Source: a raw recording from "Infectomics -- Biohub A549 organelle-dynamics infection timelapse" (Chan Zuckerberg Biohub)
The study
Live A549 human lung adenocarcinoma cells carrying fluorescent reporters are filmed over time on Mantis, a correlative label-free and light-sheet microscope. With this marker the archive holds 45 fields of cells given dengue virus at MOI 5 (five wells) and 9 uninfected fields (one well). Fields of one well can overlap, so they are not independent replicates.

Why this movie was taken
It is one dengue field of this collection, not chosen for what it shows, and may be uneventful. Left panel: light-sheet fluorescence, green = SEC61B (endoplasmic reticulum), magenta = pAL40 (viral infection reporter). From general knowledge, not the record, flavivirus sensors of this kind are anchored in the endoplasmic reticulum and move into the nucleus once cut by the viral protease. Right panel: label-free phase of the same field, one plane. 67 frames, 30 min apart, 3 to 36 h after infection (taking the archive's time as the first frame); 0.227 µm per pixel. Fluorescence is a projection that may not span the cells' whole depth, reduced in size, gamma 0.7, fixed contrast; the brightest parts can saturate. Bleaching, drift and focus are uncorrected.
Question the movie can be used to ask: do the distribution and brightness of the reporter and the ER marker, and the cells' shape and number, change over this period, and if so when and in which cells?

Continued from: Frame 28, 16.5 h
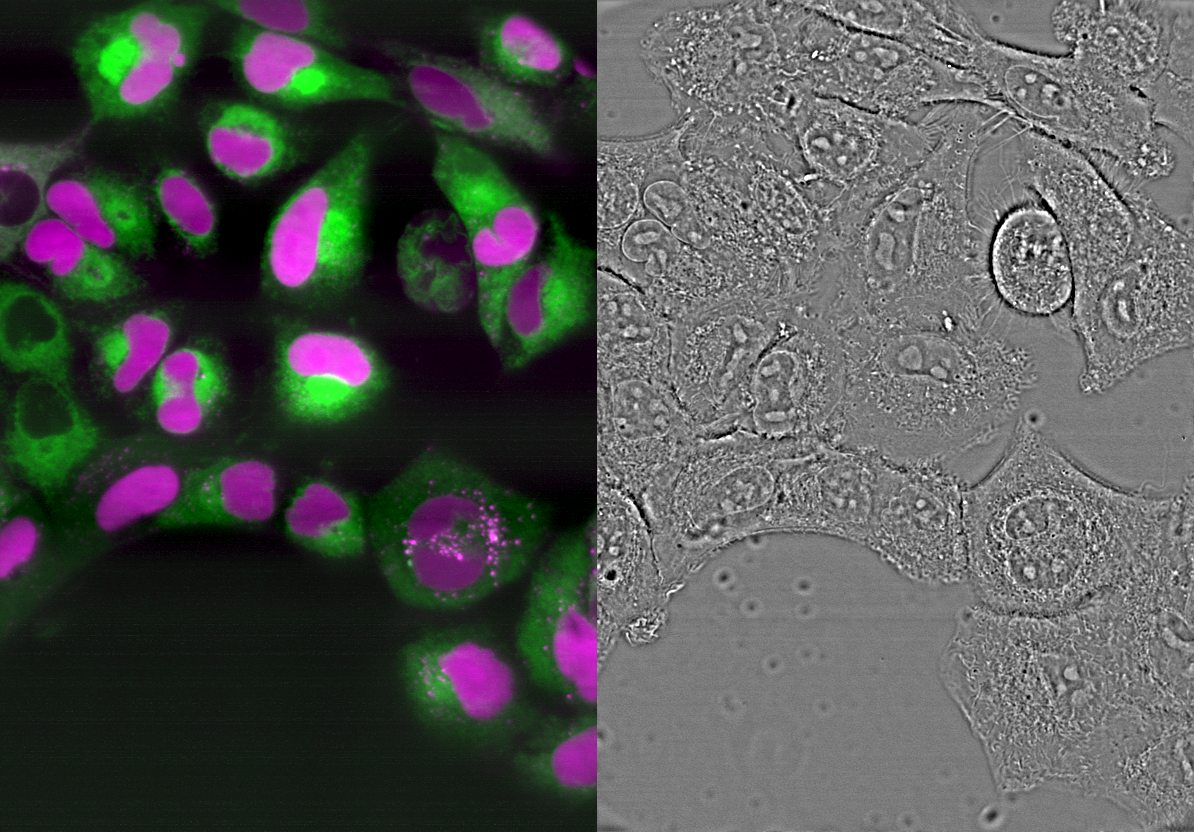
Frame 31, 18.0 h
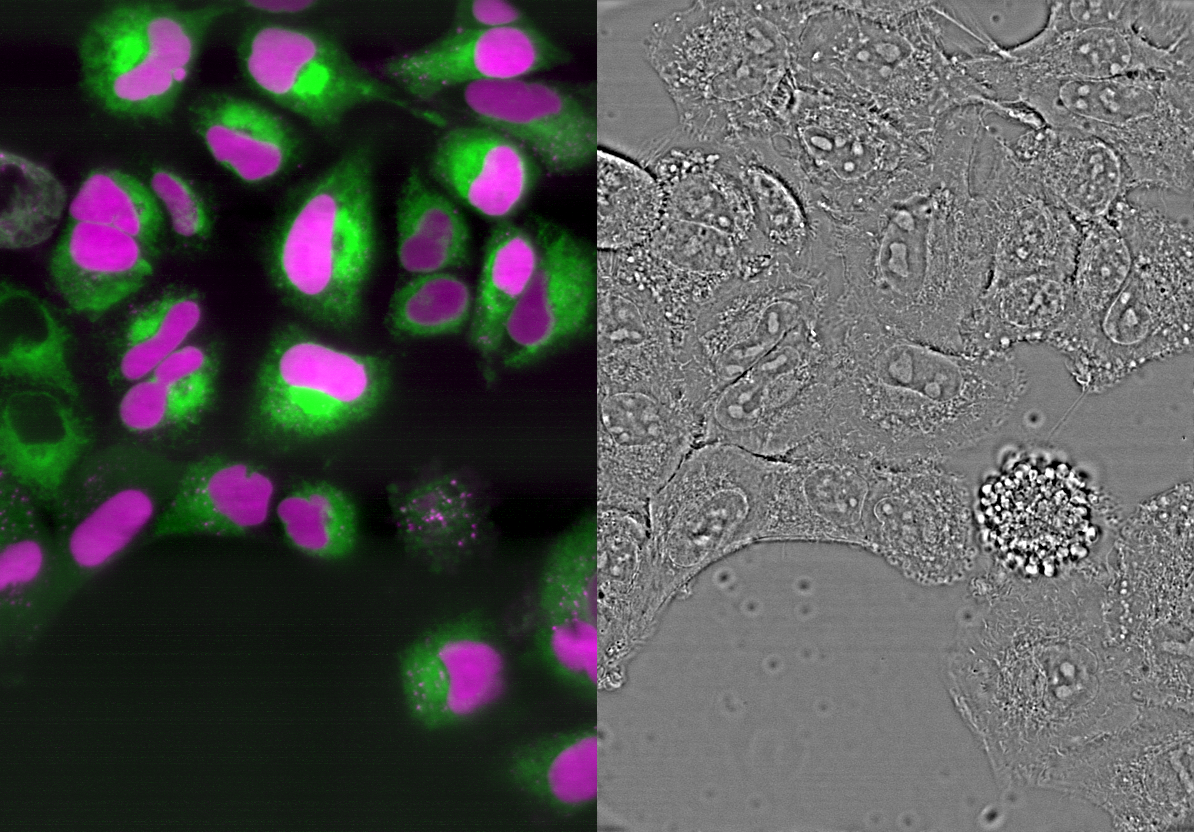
The punctate binucleate cell dies abruptly. Still spread at 17.5 h, by 18.0 h it has shrunk into a ball covered in blebs, which looks like apoptosis: caspase-driven actomyosin contraction would bleb the surface. Its diffuse nuclear pAL40 falls by about half and most SEC61B signal fades while the puncta persist, so the puncta are particulate and some soluble reporter has leaked out, dispersed into blebs or left the light sheet. Its nuclei were dimmer than most, but they stood well above its cytoplasm outside the puncta, so its non-punctate reporter was already largely nuclear before death. That is compatible with infection, though dengue need not be the cause.

The rounded right-hand cell divides by 17.5 h into daughters with modest nuclear pAL40. Its neighbour with the indented nucleus rounds by 17.0 h and also divides by 17.5 h, giving two daughters with pAL40-bright nuclei. Each pair thus keeps its mother's reporter level, as expected for re-import.

By 18.0 h the pAL40-poor upper cell at the left edge rounds and loses its dark nuclear outline, probably entering mitosis. The central sister's ER mass persists.

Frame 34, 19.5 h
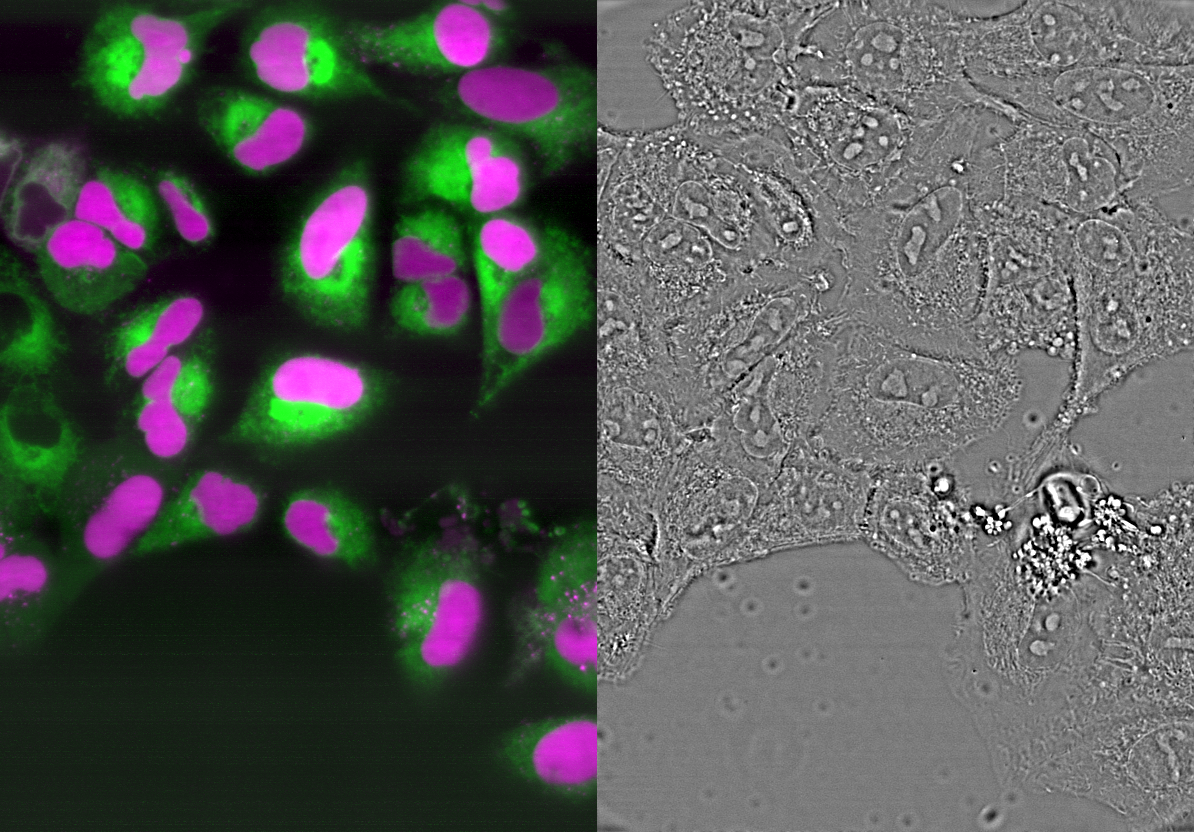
The dying binucleate cell now breaks apart, completing what looks like apoptosis. From 18.5 h its blebs separate into clusters and a few swell into clear, balloon-like vesicles, suggesting failing membrane or volume control; by 19.5 h the fragments lie scattered among and over neighbouring cells. Some larger bodies hold faint, diffuse pAL40 at 19.0 h, so part of the soluble reporter was retained in blebs. The cell below moves its nucleus toward the vacated site, but engulfment is not visible.

The rounded left-edge cell proves to have been in mitosis: by 19.0 h two daughter nuclei are present, one at the edge of the view. The fully visible one is dark relative to its neighbours, while pAL40 remains in the SEC61B-positive cytoplasm, so there is little sign of cleavage.

The central sister's dense ER persists, with a small dark hole by 19.5 h. The ER of its elongated twin also gathers below a now-indented nucleus, consistent with progressive ER remodelling but not specific to dengue.

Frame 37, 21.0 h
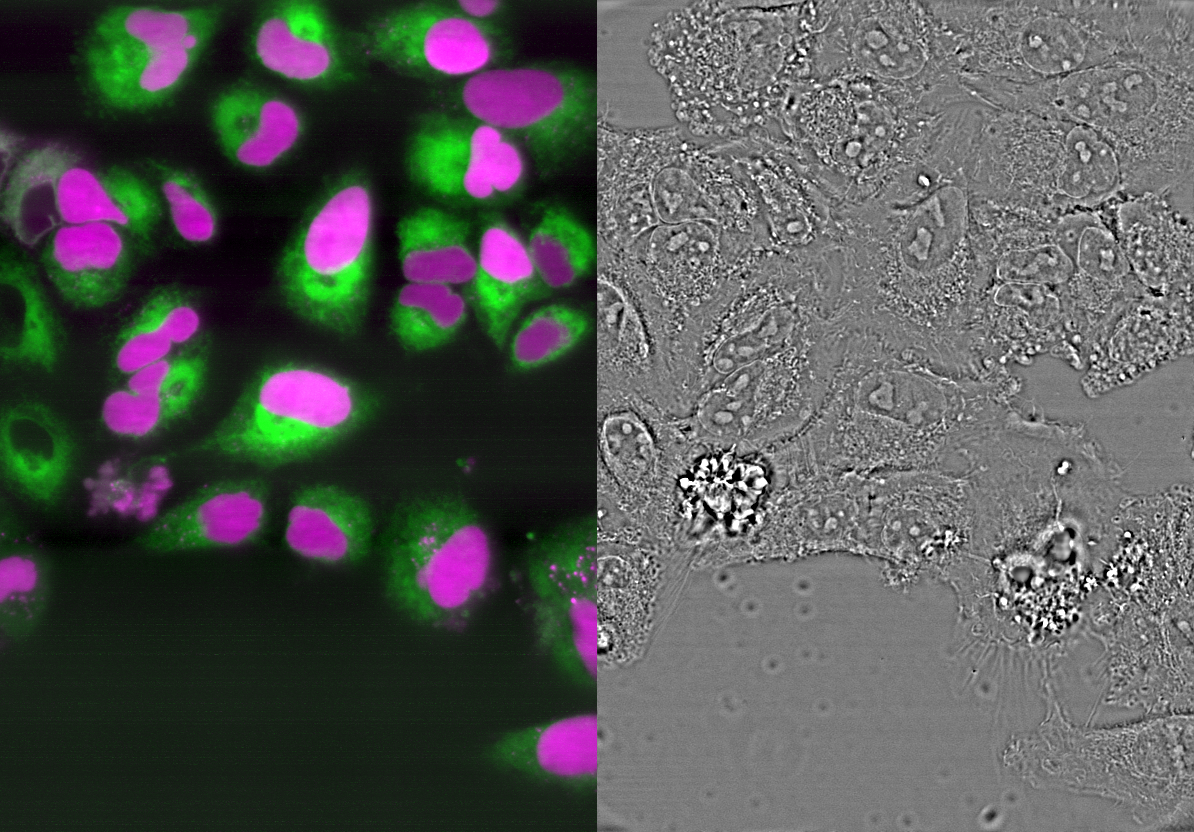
A second cell dies abruptly, this time one with a strongly pAL40-positive nucleus. The lower-left cell beside the open space is still spread with an intact nucleus at 20.5 h; by 21.0 h it is a tight cluster of blebs, with thin retraction fibres marking its former footprint. This speed and form fit apoptosis. pAL40 remains in the lobed fragments while most SEC61B signal is gone, so soluble reporter was probably packaged into blebs. Viral damage is possible: both dying cells had already moved reporter into their nuclei, but so have most survivors, so two deaths establish no link.

At the island's right, the more weakly pAL40-positive cell loses its nuclear outline by 20.0 h, rounds by 20.5 h and has two daughters by 21.0 h, again with modest nuclear pAL40, consistent with re-import.

The central sister's elongated twin and a lobed-nucleus cell at the left now show SEC61B rings around small ER-poor centres beside their nuclei. These are probably centrosome–Golgi regions, or perhaps virus-remodelled membrane. The central sister's dense ER persists.

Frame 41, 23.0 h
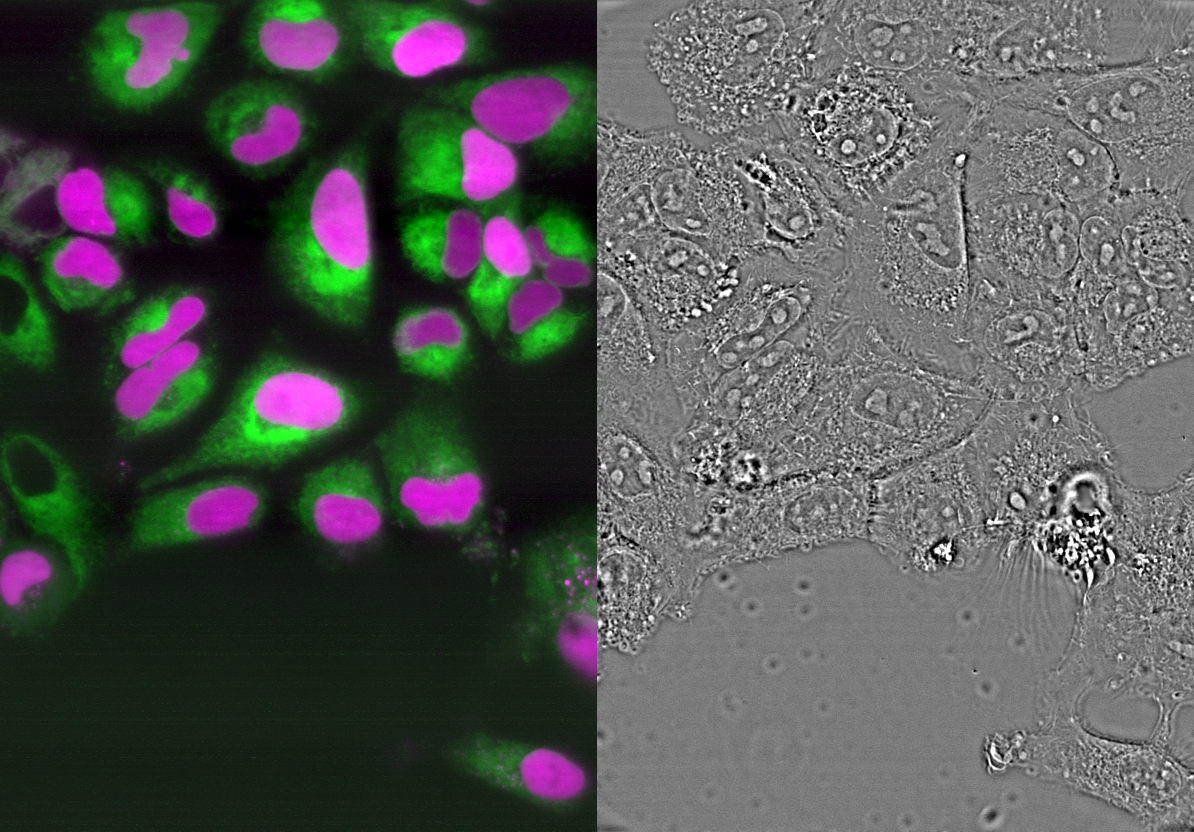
The second dying cell loses the reporter it had packaged into blebs, probably because their membranes finally fail (secondary necrosis). Its bleb cluster coalesces into a few swollen vesicles by 21.5 to 22.0 h while pAL40 fades to a diffuse haze; by 22.5 h the vesicles have shrunk and only puncta remain. The adjoining left-edge cell, its nucleus still dark, stretches alongside the vacated ground.

The pAL40-positive cell by the open space, at the lower margin, rounds by 22.0 h with its signal dim, and by 22.5 h a smaller, respread cell has a refilled nucleus. It probably divided, with the sister out of view.

The ER reorganisation is mobile rather than fixed. The ring in the central sister's elongated twin blurs by about 22.5 h, though its ER stays gathered below the nucleus, and the lower lobed-nucleus cell's ring flattens as its nucleus straightens. A shifting centrosome–Golgi region could do this, and so could viral ER compartments, which also move and merge in other infected cells (PMC10754076). The central sister's dense ER persists, and the large punctate cell's nucleus becomes indented beside its ER. Most nuclear pAL40 levels hold steady.

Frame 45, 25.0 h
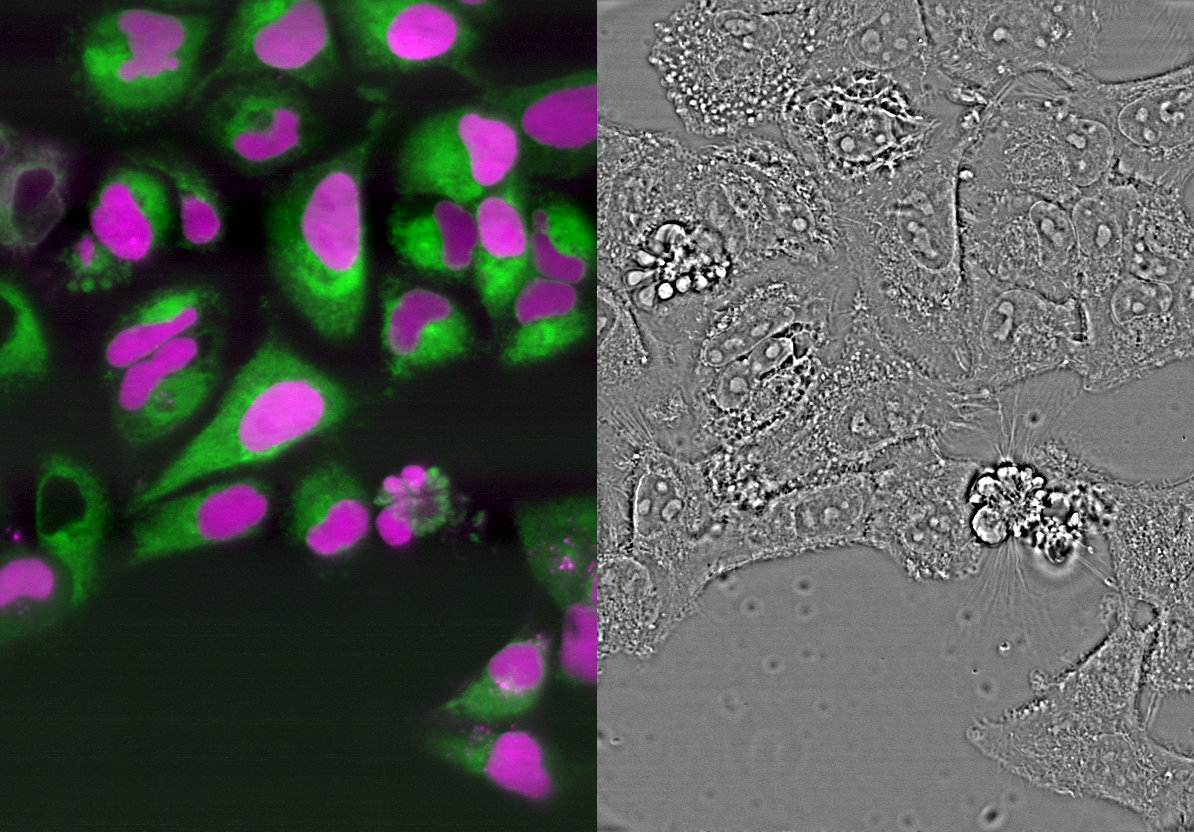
Two more cells collapse within the same half hour. The lobed-nucleus cell beside the old debris and the lower of the paired cells at the island's left still have intact, pAL40-bright nuclei at 24.5 h; by 25.0 h both are bleb clusters, again resembling apoptosis. The first packs pAL40 into large lobes around a SEC61B-positive core, anchored by retraction fibres; the second keeps mainly SEC61B-containing blebs and little pAL40. All four cells that have collapsed so far had moved reporter into their nuclei, which is compatible with virus-driven death, but most survivors have too, so no link is established.

Division continues: near the lower margin, a pAL40-positive cell spread at 24.0 h rounds by 24.5 h, with a dark central area where chromosomes probably exclude both markers. By 25.0 h at least one respread daughter has a refilled nucleus.

The central sister, now tapered, finally disperses the dense SEC61B it had held against its nucleus since about 11 h: the mass thins at 23.5 h and is gone by 24.0 h, while the nucleus stays bright. Even the most persistent ER mass in view is therefore reversible, without any loss of nuclear reporter.

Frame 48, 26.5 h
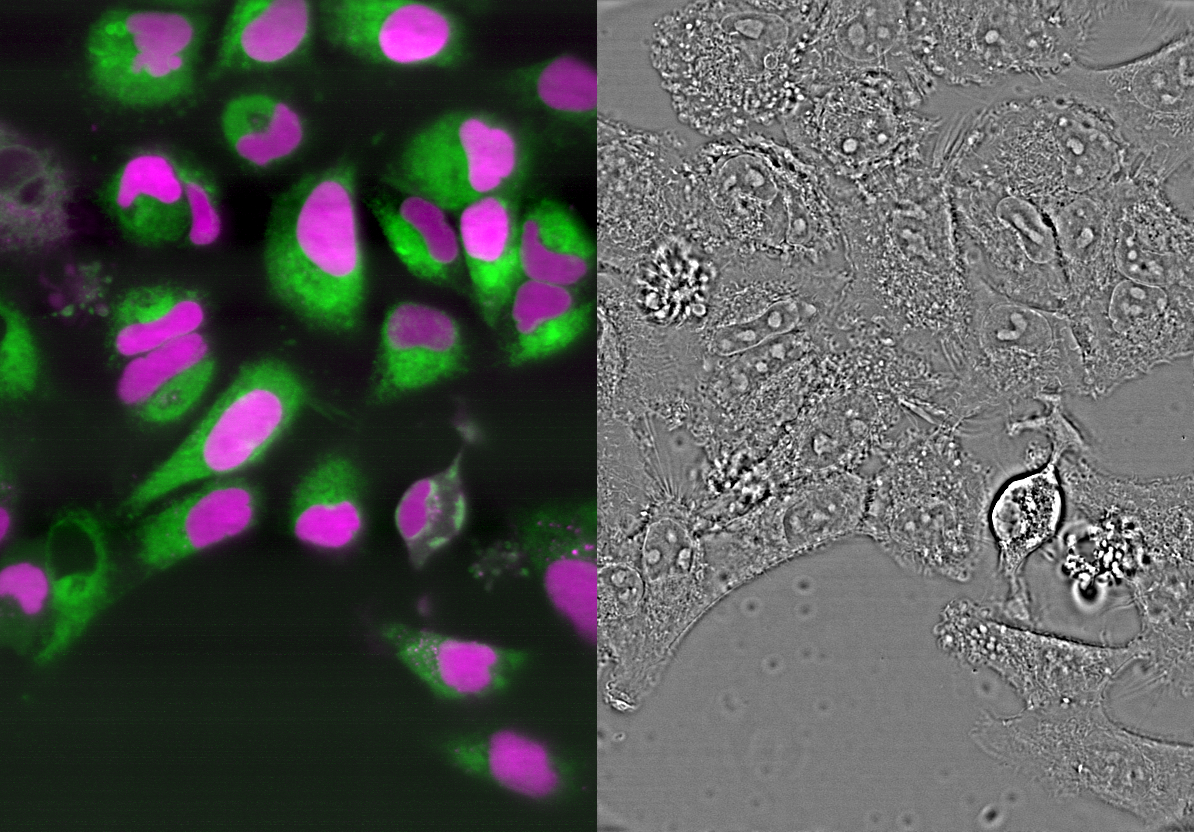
The collapsed cell beside the old debris partly reverses its blebbing, without recovering. Its bleb cluster gives way by 25.5 h to one smooth-edged, spindle-shaped body, which draws in toward an oval on thin tethers by 26.5 h. pAL40 stays in one large and one small compact body, probably pieces of nucleus, with some in the cytoplasm. That retention suggests the plasma membrane still holds. Its SEC61B is sparse and broken into patches, so the ER has not recovered. Blebs may have fused as a dying cell swells, or contraction may have eased; true recovery is unproven.

The other collapsed cell, in the left pair, follows the expected course: its pAL40 fades to haze and its SEC61B-containing blebs shrink and dim, consistent with failing membranes.

In the surviving cell beside it, the pAL40-bright nucleus bends into a horseshoe around a rounded SEC61B mass from 26.0 h, probably pressed by a crowded centrosome–Golgi region or by virus-gathered ER. The left-edge cell's nucleus stays dark as the cell extends a ruffled tip into open space.

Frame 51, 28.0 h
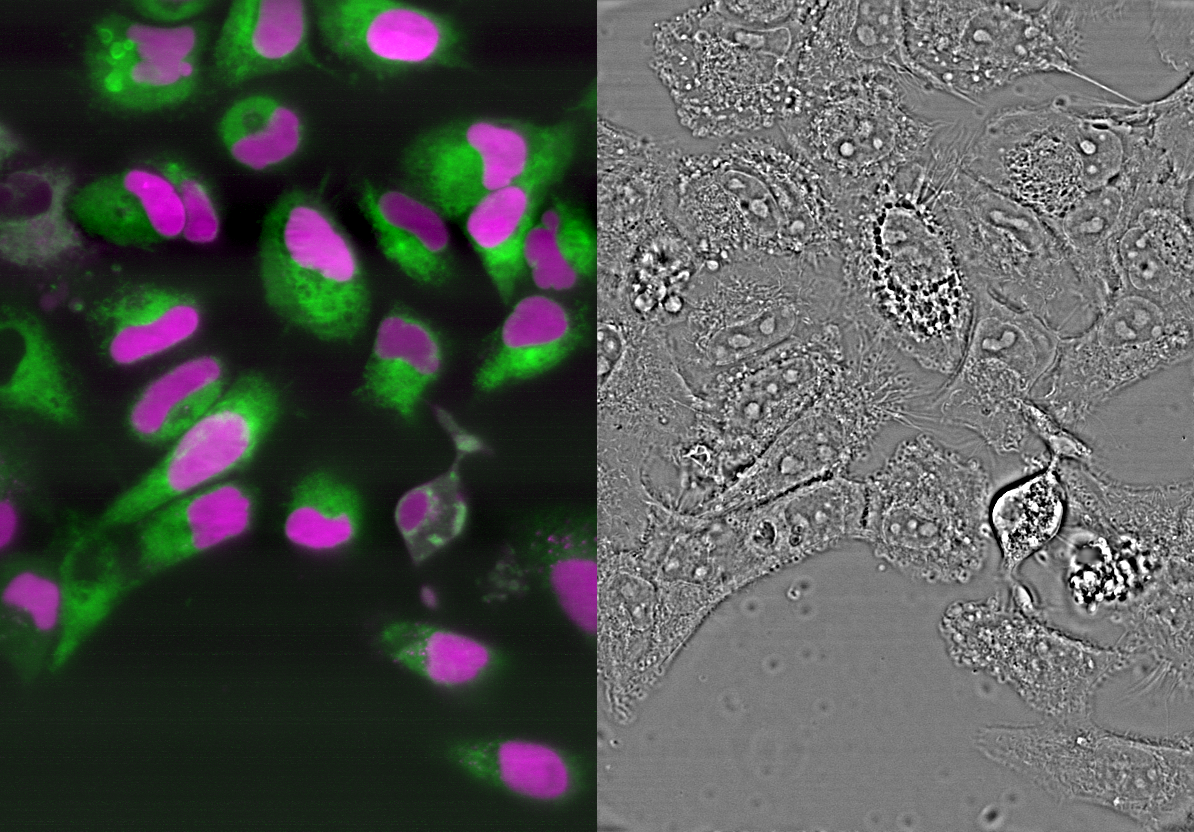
The large pAL40-bright cell in the middle of the island comes under visible stress or prepares to round up. It is flat at 27.0 h; by 27.5 h its edge has drawn in, leaving retraction fibres, and high-contrast vesicles crowd around its nucleus. By 28.0 h small gaps perforate its SEC61B, so these are probably vacuoles displacing the ER. Its nucleus stays intact and full of pAL40, which argues against completed death or mitotic breakdown. The cell at the upper right also becomes granular beside its nucleus, with less contraction.

In the SEC61B-rich cell at the top left, ring-like SEC61B bodies become prominent by 28.0 h while nuclear pAL40 dims. Swollen ER, membrane whorls or ER around vacuoles could produce them; none is specific to dengue.

The horseshoe nucleus straightens by 27.0 h as its ER mass spreads aside, so that indentation too is reversible. The collapsed spindle-shaped cell has not respread and keeps compact pAL40 bodies, so recovery looks less likely.

